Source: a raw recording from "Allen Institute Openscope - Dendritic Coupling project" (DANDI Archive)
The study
The project asks whether coupling between the distal apical dendrites and cell bodies of cortical pyramidal neurons depends on how well visual input matches predictions. Awake head-fixed mice, free to run on a wheel, were habituated to Gabor-patch sequences and natural movies, whose patterns were violated in later sessions.

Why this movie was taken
It is one excerpt of many recordings, not chosen for what it shows. A 159-day-old male (Cux2-CreERT2;Camk2a-tTA;Ai93) expresses GCaMP6f in layer 2/3 pyramidal neurons; brightening reports calcium rises. A two-photon mesoscope recorded two planes of the lateromedial visual area (LM) simultaneously. Left: nominal 55 µm, aimed at apical dendrites (may include upper somata). Right: nominal 194 µm, aimed at cell bodies. A bright cell can ghost at the same spot in the other panel. Blank screen 0-9.8 s; then regular Gabor sequences without violations to 50.2 s (four 0.3 s images, then 0.3 s blank, every 1.5 s). Running speed is 0 throughout. The 160 frames each average three raw frames (9.5 Hz; about 0.32 s per frame), so faster changes are blurred. The data were motion-corrected and denoised; contrast is fixed, set separately per panel, gamma 0.7. Scale not recorded; orientation may be rotated or mirrored.

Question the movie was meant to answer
How does calcium activity in each plane behave during the blank screen and the regular Gabor sequences, and how do the two planes compare?

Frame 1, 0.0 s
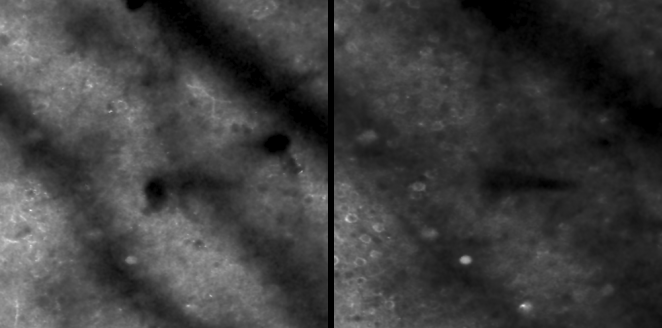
Layer 2/3 pyramidal neurons in LM, a higher visual area, send apical dendrites toward the pial surface, where the tufts meet feedback from other areas; their somata and basal dendrites below are known to receive much of the feedforward visual drive. Spikes and dendritic events open calcium channels, and GCaMP6f brightens within tens to hundreds of milliseconds, then fades more slowly. Filming both depths asks whether tuft and soma signals rise together, first on a blank screen and then during predictable Gabor sequences.

The network now looks mostly quiet, though one frame cannot separate resting fluorescence from activity. In the shallow plane, dense, finely mottled neuropil carries short bright dendrite segments and a few ring-like upper somata. In the deep plane, somata appear as rings because GCaMP6f stays out of the nucleus, and they are clearest in one cluster at the field's edge. One uniformly filled, bright deep cell is probably indicator-loaded in its nucleus, often a sign of overexpression or poor health, rather than firing; the oval at the matching shallow position is probably its ghost. Blood vessels lack the indicator: the dark round gaps are probably vessels diving into cortex, and the broad bands shadows of surface vessels, which dim the neurons beneath.

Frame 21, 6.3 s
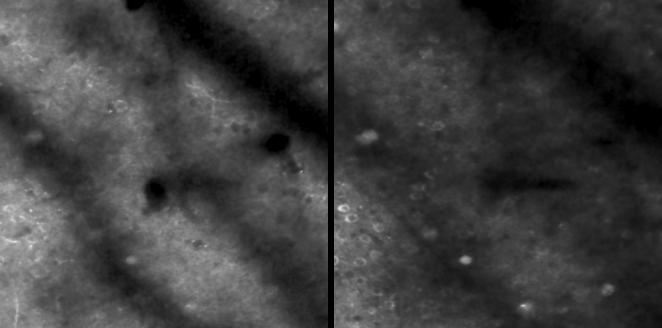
With the screen blank and the mouse still, sparse, unsynchronised spontaneous activity runs through the deep plane. Individual somata rise and fall while most neighbours stay dim. A cell bright at the start fades within about 2 s, so it had probably fired just before the recording. Another brightens by 1.6–2.2 s, dims by 4.1 s and is bright again now. The sharpest event belongs to a small bright soma that jumps by 4.1 s and then decays, and a ring-shaped soma at the edge of the cluster lights by 5.4 s; each probably fired a spike burst. One blurred, filled, lobed cell instead drifts upward from about 2.5 s, jumps at 4.7 s and is already decaying by 5.4 s, as if weak firing ended in a burst. The steady bright cell only dims slightly and smoothly, without a transient, so it shows no sign of new firing.

Shallow neuropil stays nearly constant, apart from a few puncta that flash near 3.2 s, perhaps local dendritic signals. Two other shallow brightenings match active deep cells in position and timing, so they are probably ghosts rather than evidence of tuft–soma coupling. One punctum well away from any ghost climbs and peaks with the lobed cell, near 5 s; it could be that neuron's dendrite, but one shared event is weak evidence.

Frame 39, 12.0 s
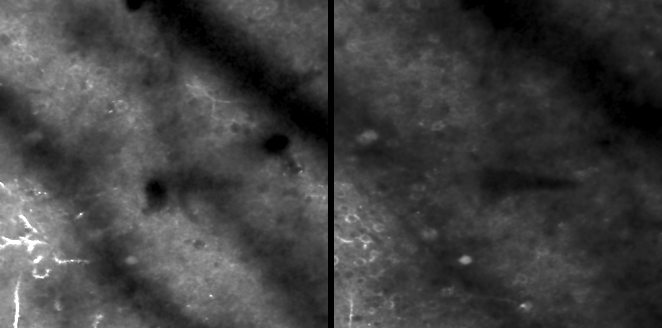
A set of dendrite branches in the shallow plane undergoes two large calcium events while the rest of the neuropil stays near baseline. Separate segments, including a beaded one that may be spiny, brighten together by 9.2 s, peak near 9.5 s, partly fade by 11.0 s and flare again by 11.7 s, peaking at 12.0 s. The first peak is about 55–80% of the second in different branches. This shared timing suggests branches of one neuron's tuft, invaded by back-propagating spikes or a dendritic calcium spike; the movie cannot say which. The first event peaks before the Gabors begin at 9.8 s, so the tuft can fire strongly without patterned input. The second starts soon after the second sequence begins at 11.3 s, but one event cannot show that the images caused it.

The deep plane shows the same branch pattern at 12.0 s, so this is probably ghosting. No deep soma clearly brightens with it, and the parent cell may lie outside this plane. Elsewhere, an active deep cell fades by 7.3 s, as another ring-shaped soma briefly lights, and the slow filled cell declines. Neither plane shows a population-wide response to the first Gabors.

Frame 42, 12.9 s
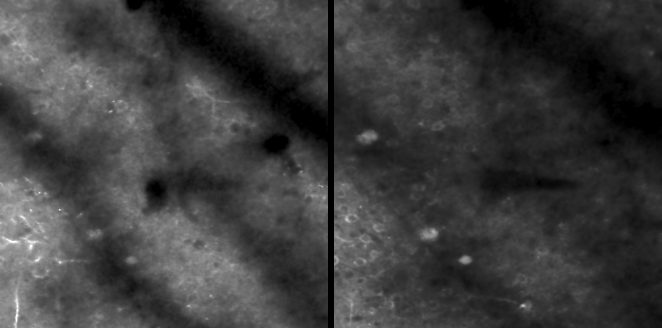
The tuft's calcium event is ending: its separate branches, together with a short outlying segment, dim in step from 12.0 to 12.9 s but stay above the surrounding neuropil. Their shared decay strengthens the one-neuron reading and probably combines calcium clearance with GCaMP6f's slower unbinding. The matching branches in the deep plane fade too, as ghosts should.

Meanwhile two separate deep cells brighten, probably after spiking: a blurred soma rises sharply by 12.6 s and further by 12.9 s, while the lobed soma rises modestly, peaks at 12.6 s and is already dimming. Fainter copies at the same shallow positions are probably ghosts. The shallow punctum that rose with the lobed soma near 5 s brightens with it again by 12.6 s, away from its ghost and against the tuft's decay, so it may be a dendrite of that cell. A thin process leading toward another deep soma also becomes clearer while that soma stays unchanged, probably its dendrite carrying a local calcium rise. These rises fall around the end of the second Gabor sequence, but most neighbours stay unchanged, so a visual response cannot be separated from spontaneous firing.

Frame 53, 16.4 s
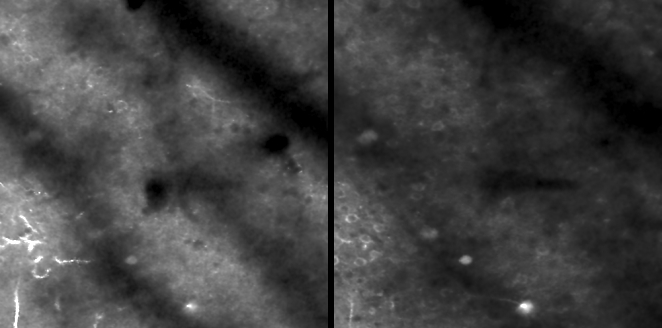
Two separate neurons each have a large calcium event, about 2 to 3 s apart. The deep cell with the clear process brightens strongly by 13.6 s and peaks near 14.2–14.5 s, when a second thin process also lights. This supports the earlier reading of a dendrite: a spike burst probably back-propagates into its processes, which fade before the soma. The bright spot at its shallow position is probably a ghost. A nearby shallow segment, off the visible deep process, brightens in step and fades by 15.1 s. It could be this neuron's tuft, but the connection is not visible.

The earlier tuft stays near its low level until 16.1 s, then its branches flare together by 16.4 s. Repeating the same pattern strengthens the one-neuron reading, again with no clear deep soma partner. The two flares since the Gabors began both fall early in a sequence, yet the two intervening sequences evoke none and the 9.5 s event came on the blank screen, so visual driving remains unproven. The two deep cells active at 12.9 s have faded.

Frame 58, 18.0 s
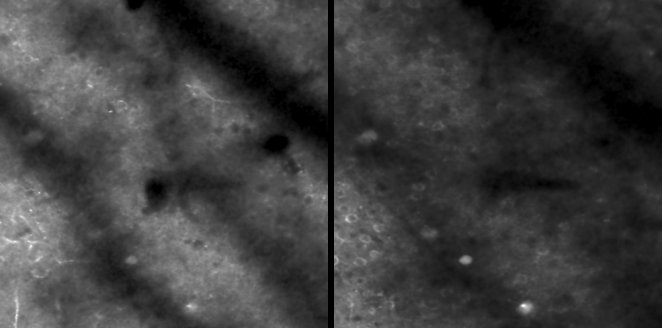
The tuft's latest large calcium event holds near its peak from 16.4 to 16.7 s and then collapses in about a second. Its branches, the beaded process, the separate vertical segment at the field's edge and a short slanted segment all dim steeply together by 17.0 s, then more slowly to 18.0 s, when the thickest branches still stand out. This lockstep decay again supports a single neuron, its input having probably ended while calcium was pumped out and GCaMP6f let go of it. A new Gabor sequence begins near 17.3 s without re-igniting the tuft, so it does not respond to every repeat.

The deep cell with the visible dendrite declines far more gradually: its process is nearly lost by about 17.4 s, yet its soma remains bright at 18.0 s. In other neurons, thin dendrites clear calcium faster than somata because of their high surface-to-volume ratio, though continued firing could also sustain the soma. Most other deep cells barely change.

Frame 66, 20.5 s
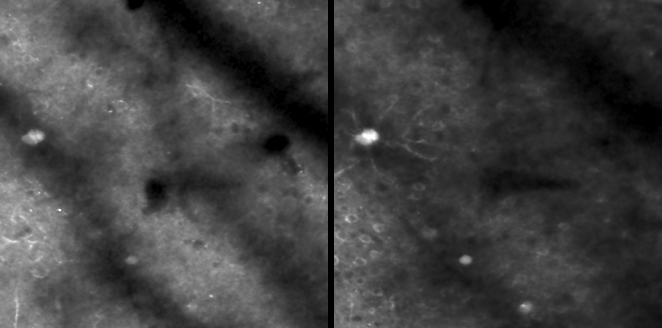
A deep neuron that had been dim and slowly fading undergoes a large calcium event, with soma and dendrites rising together. It is still dim at 19.6 s, bright by 20.2 s and brighter at 20.5 s, when thin, partly beaded processes radiate from it on several sides. This pattern is probably a spike burst back-propagating into basal dendrites; averaging hides whether soma or dendrites led. The filled, lobed soma could reflect indicator in the nucleus or two overlapping cells.

The matching shallow brightening is probably a ghost. The shallow punctum beyond it is not: it lies away from the ghost, jumps by 20.2 s with a short faint process beside it, and has no deep counterpart bright enough to cast it. It rose with this soma near 5 and 12.6 s too, so it is probably this neuron's apical dendrite crossing the plane, although no connection is visible. The rise falls late in one Gabor sequence or in the blank after it, unlike the tuft's flares since the Gabors began, and most neighbours stay quiet.

Another deep cell flickers briefly around 18.9–19.3 s, while the earlier dendrite-bearing cell keeps declining. The earlier tuft, too, keeps dimming without a new flare.

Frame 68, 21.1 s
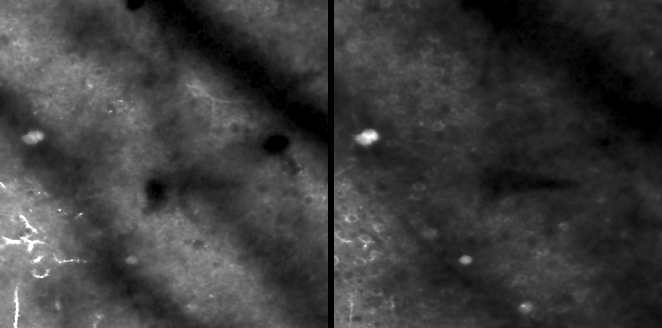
The same tuft has another large calcium event. Its branches brighten slightly by 20.8 s and then flare together by 21.1 s, along with the beaded process, the vertical segment and short outlying pieces. The recurring pattern again fits one neuron. A curved, ring-like structure flares with it, so it may be a bending branch rather than an upper soma. The deep copy is probably still a ghost, with no clear soma partner.

The three flares since the Gabors began all start within the first 0.8 s of a sequence (by 0.4, 0.6 and 0.8 s), which could hint at a loose stimulus preference. Most sequences evoke none, however, and the 9.5 s event needed no Gabors, so unreliable visual drive, internal state and chance all remain possible.

The deep neuron that fired by 20.2 s is already recovering: its thin dendrites have nearly vanished by 21.1 s while its soma stays bright, consistent with faster dendritic clearance. Its dendrites fade as the tuft rises, and it was not clearly active during the earlier flares, so it is probably not the tuft's parent.

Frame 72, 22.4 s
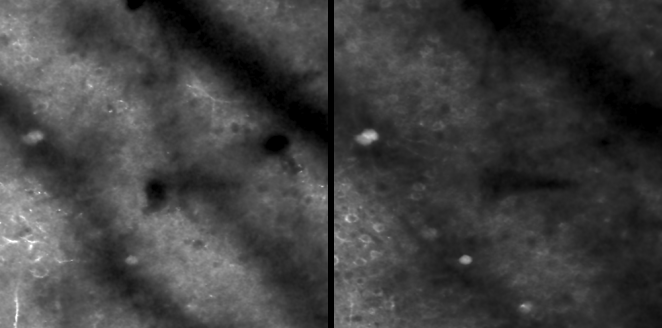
The tuft's latest calcium event stays near its peak from 21.1 to 21.5 s, then falls steeply by 21.8 s and more slowly to 22.4 s. This closely repeats the 16.4 s event, suggesting a brief burst followed by calcium clearance and GCaMP6f unbinding; display saturation could flatten the apparent peak. The branches decline together but not to the same visibility: the oblique branch, the outlying slanted segment and the far end of the beaded process nearly disappear, while the thicker branches and vertical segment remain clear. Smaller calibre probably speeds clearance, although a weaker starting signal would look similar. Nearby puncta persist, so the tissue is not simply dimming.

A new Gabor sequence begins near 21.8 s without visibly re-igniting the tuft, again arguing against a reliable response to every repeat. In the deep plane, the recently active lobed soma keeps dimming as its shallow ghost does, without a second rise. Most other somata stay unchanged.

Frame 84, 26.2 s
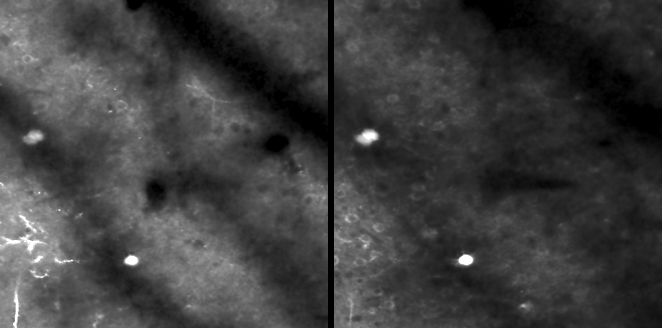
A second set of shallow branches appears beside the recurrent tuft and lights with a deep soma. From 24.3 to 24.6 s a round, filled deep soma jumps toward the display limit, and by 24.6–24.9 s a slanted branch running past the tuft, its short end piece and fragments below the ring-like structure brighten. These pieces were barely visible in the tuft's big flares, so they probably belong to another neuron, perhaps the round cell itself. The tuft rises partway over the same second, and the lobed soma and the shallow punctum rise by 24.9 s. The round cell starts before the 24.8 s Gabor onset, so that onset did not trigger it; shared spontaneous input, a state change or chance could align the cells. Short processes light beside the round soma and fine ones around the lobed soma, consistent with back-propagating spikes. The round cell shows that uniform filling, which the first note linked to indicator overload, need not mean inactivity.

The second branch set fades from 25.6 s, whereas the tuft flares strongly by 26.2 s, in the blank between sequences. Their different timing supports two neurons and weakens the tuft's apparent phase preference. The lobed soma is dimming, so it is probably not the tuft's parent; saturation could hide a matching rise in the round soma. Bright shallow spots over both somata are probably ghosts.

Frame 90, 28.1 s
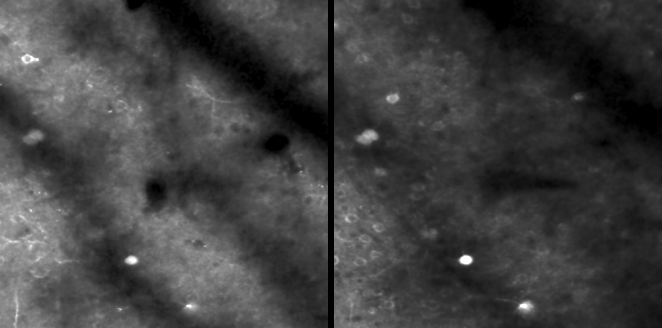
The tuft's event ends as before: its branches hold together until 26.5 s, drop sharply by 26.8 s and then fade slowly, so its input has probably stopped while calcium clears.

The dendrite-bearing deep cell last active around 14 s now fires again. Its process and soma brighten from 27.1 s, and the soma is bright by 27.5–27.8 s, probably after a spike burst that invades the dendrite. The shallow segment beside its ghost rises with it from 27.1 s and is fading by 28.1 s. This second clear joint event strengthens the case that it belongs to this neuron's own tuft, though no connection is visible.

By 28.1 s, a ring-shaped upper soma in the shallow plane lights abruptly with a short process, as do three separate deep somata. Their shared rise just after the 27.8 s Gabor onset could be visual drive, but earlier onsets lacked such a response, so shared spontaneous input or chance remains possible. The round and lobed cells' shallow ghosts dim, suggesting that both somata are recovering.

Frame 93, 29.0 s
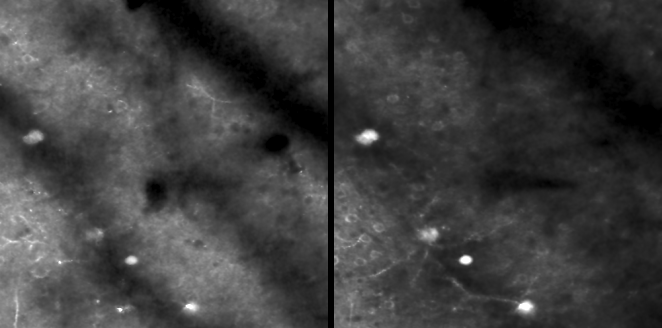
Three deep neurons fire late in the Gabor sequence, while the cells that lit near its start have already recovered. The dendrite-bearing cell gets a second calcium rise on top of its last one: its process strengthens by 28.7 s, and soma and process are brighter still at 29.0 s. A second, blurred, filled soma between it and the deep cluster changes little until 28.7 s, then brightens by 29.0 s as thin, partly beaded dendrites light on several sides, probably basal dendrites invaded by back-propagating spikes. Shared input could align the cells, but so could chance.

The shallow segment paired with the dendrite-bearing cell flares again, a third joint event favouring its own tuft. The newly active cell's shallow spot is probably a ghost, and the recurrent tuft stays low.

The lobed soma jumps by 28.7 s, yet its shallow punctum stays flat, so not every somatic event appears there. In layer 5 neurons of V1, about 40% of somatic events likewise weaken before reaching the tuft (PMC6974354). Both lobes rise together, as in its other events, so one unevenly filled cell is at least as likely as two overlapping ones.

The ring-shaped upper soma and the deep somata that lit with it are nearly back to baseline by 28.7 s, suggesting brief bursts.

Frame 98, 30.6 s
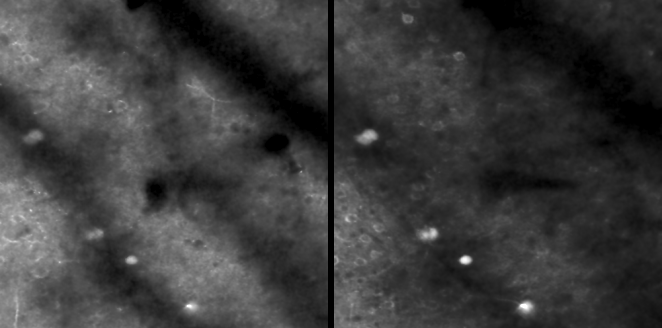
The two deep neurons that fired together are recovering, and their thin dendrites again clear before their somata. The blurred cell's radiating dendrites stay bright to 29.4 s, drop sharply by 29.7 s and nearly vanish by 30.0 s, while its soma remains bright at 30.6 s. It now looks distinctly lobed, so uneven indicator or overlapping cells are possible. The dendrite-bearing cell's process fades on much the same schedule, as does the paired shallow segment, consistent with its own tuft. A short shallow process ending in a bright spot also fades then; it could belong to either cell.

Meanwhile two ring-shaped deep somata far from these cells light together by 30.0 s, hold at 30.3 s and begin to dim by 30.6 s, probably after brief bursts. Faint shallow rings at matching positions at 30.3 s are probably ghosts. Their rise comes within about 0.7 s of the 29.3 s Gabor onset, so shared visual drive is possible, but one event cannot exclude spontaneous input. The recurrent tuft stays low through this sequence.

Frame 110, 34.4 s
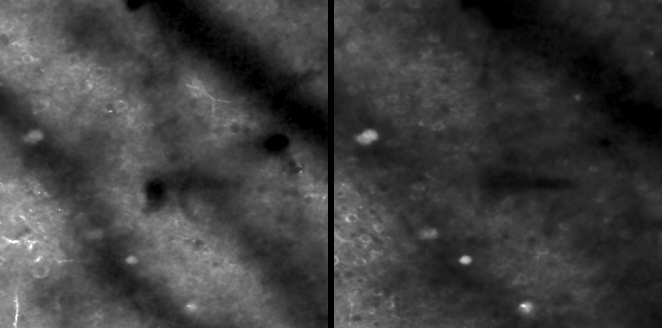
The recurrent tuft fires again, and a smaller calcium rise follows about 3 s later. Its branches are quiet at 30.6 s, flare together by 31.2 s, drop steeply by 31.9 s and fade more slowly to 33.8 s. By 34.1–34.4 s the same branches have partly brightened again, probably from renewed spiking or dendritic input. In the flare, only the lower edge of the curved, ring-like structure lights strongly, favouring a bending branch over an upper soma. The deep copy again looks like a ghost, with no clear soma partner.

Both rises come within about 0.6 s of a Gabor onset (30.8 and 33.8 s), so loose visual locking remains possible; the sequence between them evoked nothing, so any drive is unreliable.

Most deep cells are meanwhile recovering, including the blurred cell and the two distant ring-shaped somata. The dendrite-bearing soma interrupts its decay with a small rise near 32 s, without a clear answer in its process or shallow segment. The lobed soma also rises modestly by 33.1 s, and its shallow punctum brightens a little with it. A small deep spot, perhaps a soma, newly lights beside the vessel shadow by 34.4 s.

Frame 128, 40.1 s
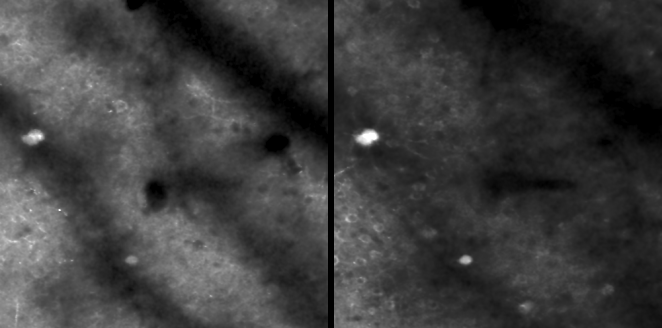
The lobed deep neuron fires two strong bursts, the second building on the first before it has cleared. Its soma dims until 36.6 s, jumps by 37.2 s and peaks at 37.6–37.9 s, falls through 38.2 s to a trough at 39.1 s, then climbs again to near the display limit at 40.1 s. Thin processes on opposite sides follow it, brightening modestly with the first burst, weakening in the dip and strongest overall near 40.1 s, probably as spikes invade its dendrites. The first burst starts within about 0.4 s of the 36.8 s Gabor onset, but the second is already rising at 39.4 s, before the 39.8 s onset, so stimulus locking stays unproven.

The shallow punctum paired with this cell brightens with both bursts, further supporting a dendrite of the same neuron. The recurrent tuft instead decays to near baseline without an evident flare, more evidence that this soma is not its parent.

Elsewhere, one ring-shaped deep soma lights only at 38.2 s and a filled one peaks at 39.1 s, again sparse and unsynchronised. The dendrite-bearing and blurred cells keep fading.

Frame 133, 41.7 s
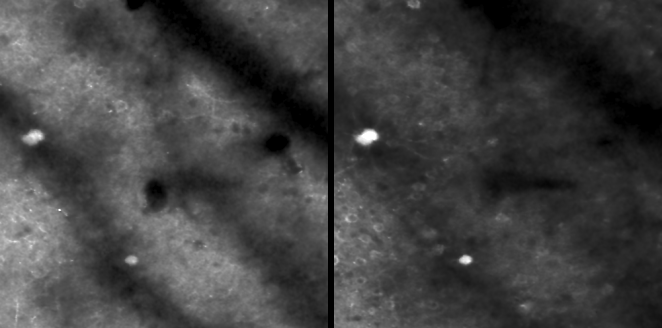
Activity spreads to a new set of deep neurons while the lobed soma stays near the display limit. Its thin processes dim somewhat after 40.1 s but remain visible at 41.7 s, and its shallow punctum peaks near 41.0 s and is still bright. Dendrites that had cleared within about a second after its 20.5 s burst now stay lit, which points to continued firing.

The round, filled soma jumps by 40.4 s, peaks near 40.7 s and then fades slowly, probably after a spike burst. Its shallow copy follows it, as a ghost should. The second branch set, which lit with it at 24.6–24.9 s, does not respond clearly. If those branches are its own, this smaller event did not reach them; otherwise the earlier match was coincidence.

Other deep somata join one by one: a small one lights by 40.7 s, one at the field's edge by 41.0 s, and another, ring-shaped, is clear by 41.7 s. These staggered starts, spread from early in one Gabor sequence to just after the 41.3 s onset, look more like sparse, independent firing than a locked population response, though cells could prefer different images. The edge soma's shallow copy is probably a ghost. The recurrent tuft stays low.

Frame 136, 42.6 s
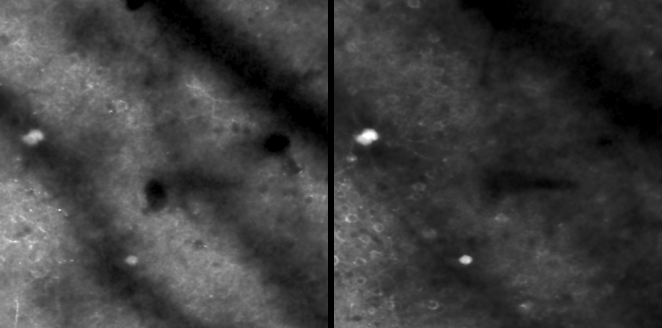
Brief calcium events pass from one deep neuron to another, while the recurrent tuft stays close to baseline. A small deep cell close to the lobed soma brightens abruptly by 42.0 s, holds to 42.3 s and is mostly dim again by 42.6 s, as expected if a short spike burst ends quickly. Its brightest part is a compact spot, and the fine process beside it could belong to either cell, so a local dendritic event of the lobed neuron is also possible. A distant ring-shaped soma that had risen by 41.7 s stays bright, while the ring-shaped one seen at 41.7 s has already faded, as has the edge soma. This turnover within one Gabor sequence again suggests sparse firing, although different image preferences could also stagger it.

In the shallow plane, the tuft's oblique branches brighten only slightly at 42.0–42.3 s, to about a tenth of a full flare, and are dimming by 42.6 s. The lobed and round somata keep recovering, and the lobed cell's dendrites and shallow punctum dim with it.

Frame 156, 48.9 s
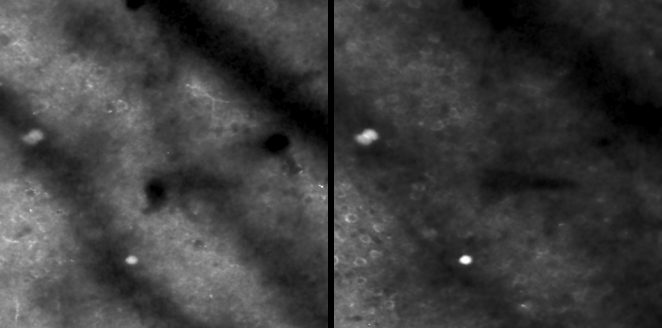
Several neurons become active in a staggered order, and the round soma's event again coincides with the second shallow branch set. The lobed soma and its shallow punctum rise by 43.6 s. The round soma jumps by 44.2 s, and the slanted branch and its neighbouring fragments begin to light in that same frame, strengthening through 44.8–45.1 s. The recurrent tuft joins last, flaring modestly at 44.8 s and peaking at 45.1 s; a distant deep soma lights then too. The round and lobed cells start before the 44.3 s Gabor onset, so it did not trigger them.

This repeats the 24.6–24.9 s grouping, making the round cell a candidate owner of the second branch set, although no link is visible and its 40.4 s event lacked a partner there. Shared input, a state change or chance could still explain the tuft's company. The round cell stayed quiet during several earlier tuft flares, so it is probably not the tuft's parent.

By 45.8 s the tuft and the second branches are nearly dark, while the round soma still looks bright at 48.9 s. Display saturation hides its early decay, but large calcium loads or indicator overload may also prolong it. A seam shows between the lobes as the lobed cell fades.

Later sequences recruit little: a blurred deep soma brightens only near 48.0 s, and shallow puncta flash at 48.9 s, possibly boutons or spines.

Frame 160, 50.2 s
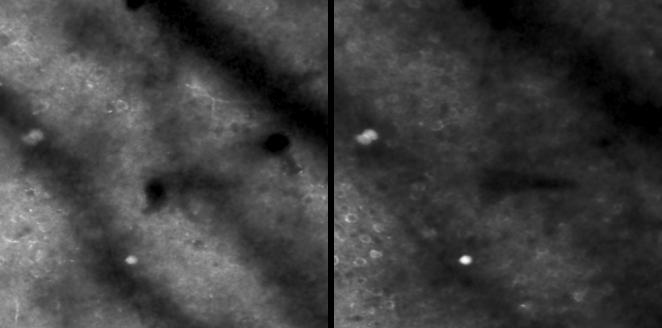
Activity ends as it began, with brief calcium events passing between scattered deep neurons. In the cluster, a soma barely above its neighbours at 49.2 s jumps by 49.5 s, holds to 49.9 s and is largely dim by 50.2 s, probably after a short spike burst. A distant ring-shaped soma appears at 49.5 s, is clearest at 49.9 s and has faded by 50.2 s, when another soma elsewhere lights in the blank after the images. The first two rise about 0.7 s into the sequence, so preference for a particular image is possible, but staggered spontaneous firing fits equally well.

In the shallow plane, the paired puncta seen at 48.9 s fade by 49.5 s, while the recurrent tuft stays low. The lobed soma dims further, still slowly, and its shallow punctum is back at baseline.

Across the movie, neither plane shows a consistent population response to Gabor onsets. Deep activity is spread over many somata; the clearest shallow activity is one recurrent tuft without an identified soma. Three smaller shallow structures do rise with a deep cell: the punctum with the lobed soma, the segment with the dendrite-bearing cell and the second branch set with the round soma. Each is a candidate for coupling, but no connection is visible.

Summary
Layer 2/3 pyramidal neurons in LM integrate input at the soma and in tufts near the pia; spikes or dendritic events admit calcium, which GCaMP6f reports. Here most neurons stayed quiet while a few fired in turn.

On the blank screen, individual deep somata rose and fell out of step. One shallow set of branches, probably a single neuron's tuft, already had a large event at 9.5 s, before the Gabors, then flared near 12.0, 16.4, 21.1, 26.2 and 31.2 s and more weakly at 34.1 and 45.1 s. Its branches lit together and mostly collapsed within about a second.

Deep events passed between scattered somata. Bursts in the dendrite-bearing cell (14 and 27–29 s) and the lobed soma (20.5, 24.9 and 37–44 s) also lit thin processes, probably dendrites invaded by back-propagating spikes, which often cleared before their somata. The round, filled soma fired at 24.6, 40.4 and 44.2 s; a second set of shallow branches lit with the first and last of these. At 50.2 s activity was again sparse.

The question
The movie answers partly. Both planes show sparse activity during the blank screen and the Gabors; neither shows a consistent response to onsets, and rises are spread over the stimulus cycle. Summed rises were about 2.5 times larger per second during the Gabors, but a few neurons dominate, the blank lasts only 9.8 s and the tuft fired strongly within it, so this cannot be called visual drive.

The planes differ: deep activity is spread over many somata, whereas shallow activity is dominated by one tuft over nearly steady neuropil. Bright shallow copies of deep cells are probably ghosts, so they are not evidence of coupling. The tuft's parent soma was never identified. Three shallow structures away from their partners' ghosts are better candidates: a punctum that rose with most lobed-soma bursts, a segment that rose with the dendrite-bearing cell in three clear events, and the second branch set, which rose with two of three round-soma events. No connection is visible for any of them.

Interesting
1. Coupling looks incomplete. The lobed soma's 28.7 s event left its punctum flat, and the round soma's 40.4 s event left the second branches quiet. In layer 5 neurons of V1, about 40% of somatic events weaken before the tuft (PMC6974354). Confidence is moderate for the lobed pair and low for the round pair. Tracing both in a z-stack, then comparing event sizes over an hour with ghosts removed, would test it.

2. After events at 9.5 and 12.0 s, the tuft's next four large flares came 4.7–5.1 s apart, then the spacing broke down. Slow fluctuations in arousal or intrinsic recovery could explain this; three sequences last 4.5 s, so stimulus rhythm could contribute. The first 2.5 s gap and the blank-screen event argue against a strict rhythm. Confidence is low. Longer blank and Gabor recordings with pupil tracking would test it.

3. The lobed soma takes about 2 s to lose half its signal after the 20.5 s burst, against about 0.6 s for the tuft and similar or shorter times for brief ring-shaped cells; the round soma is also slow, though saturation hides its peak. Nuclear indicator, overexpression, heavy calcium loads or continued firing could explain it. Both lobes rise in every event, so one unevenly filled cell is at least as likely as two. Cell-attached recording and a z-stack would separate these.

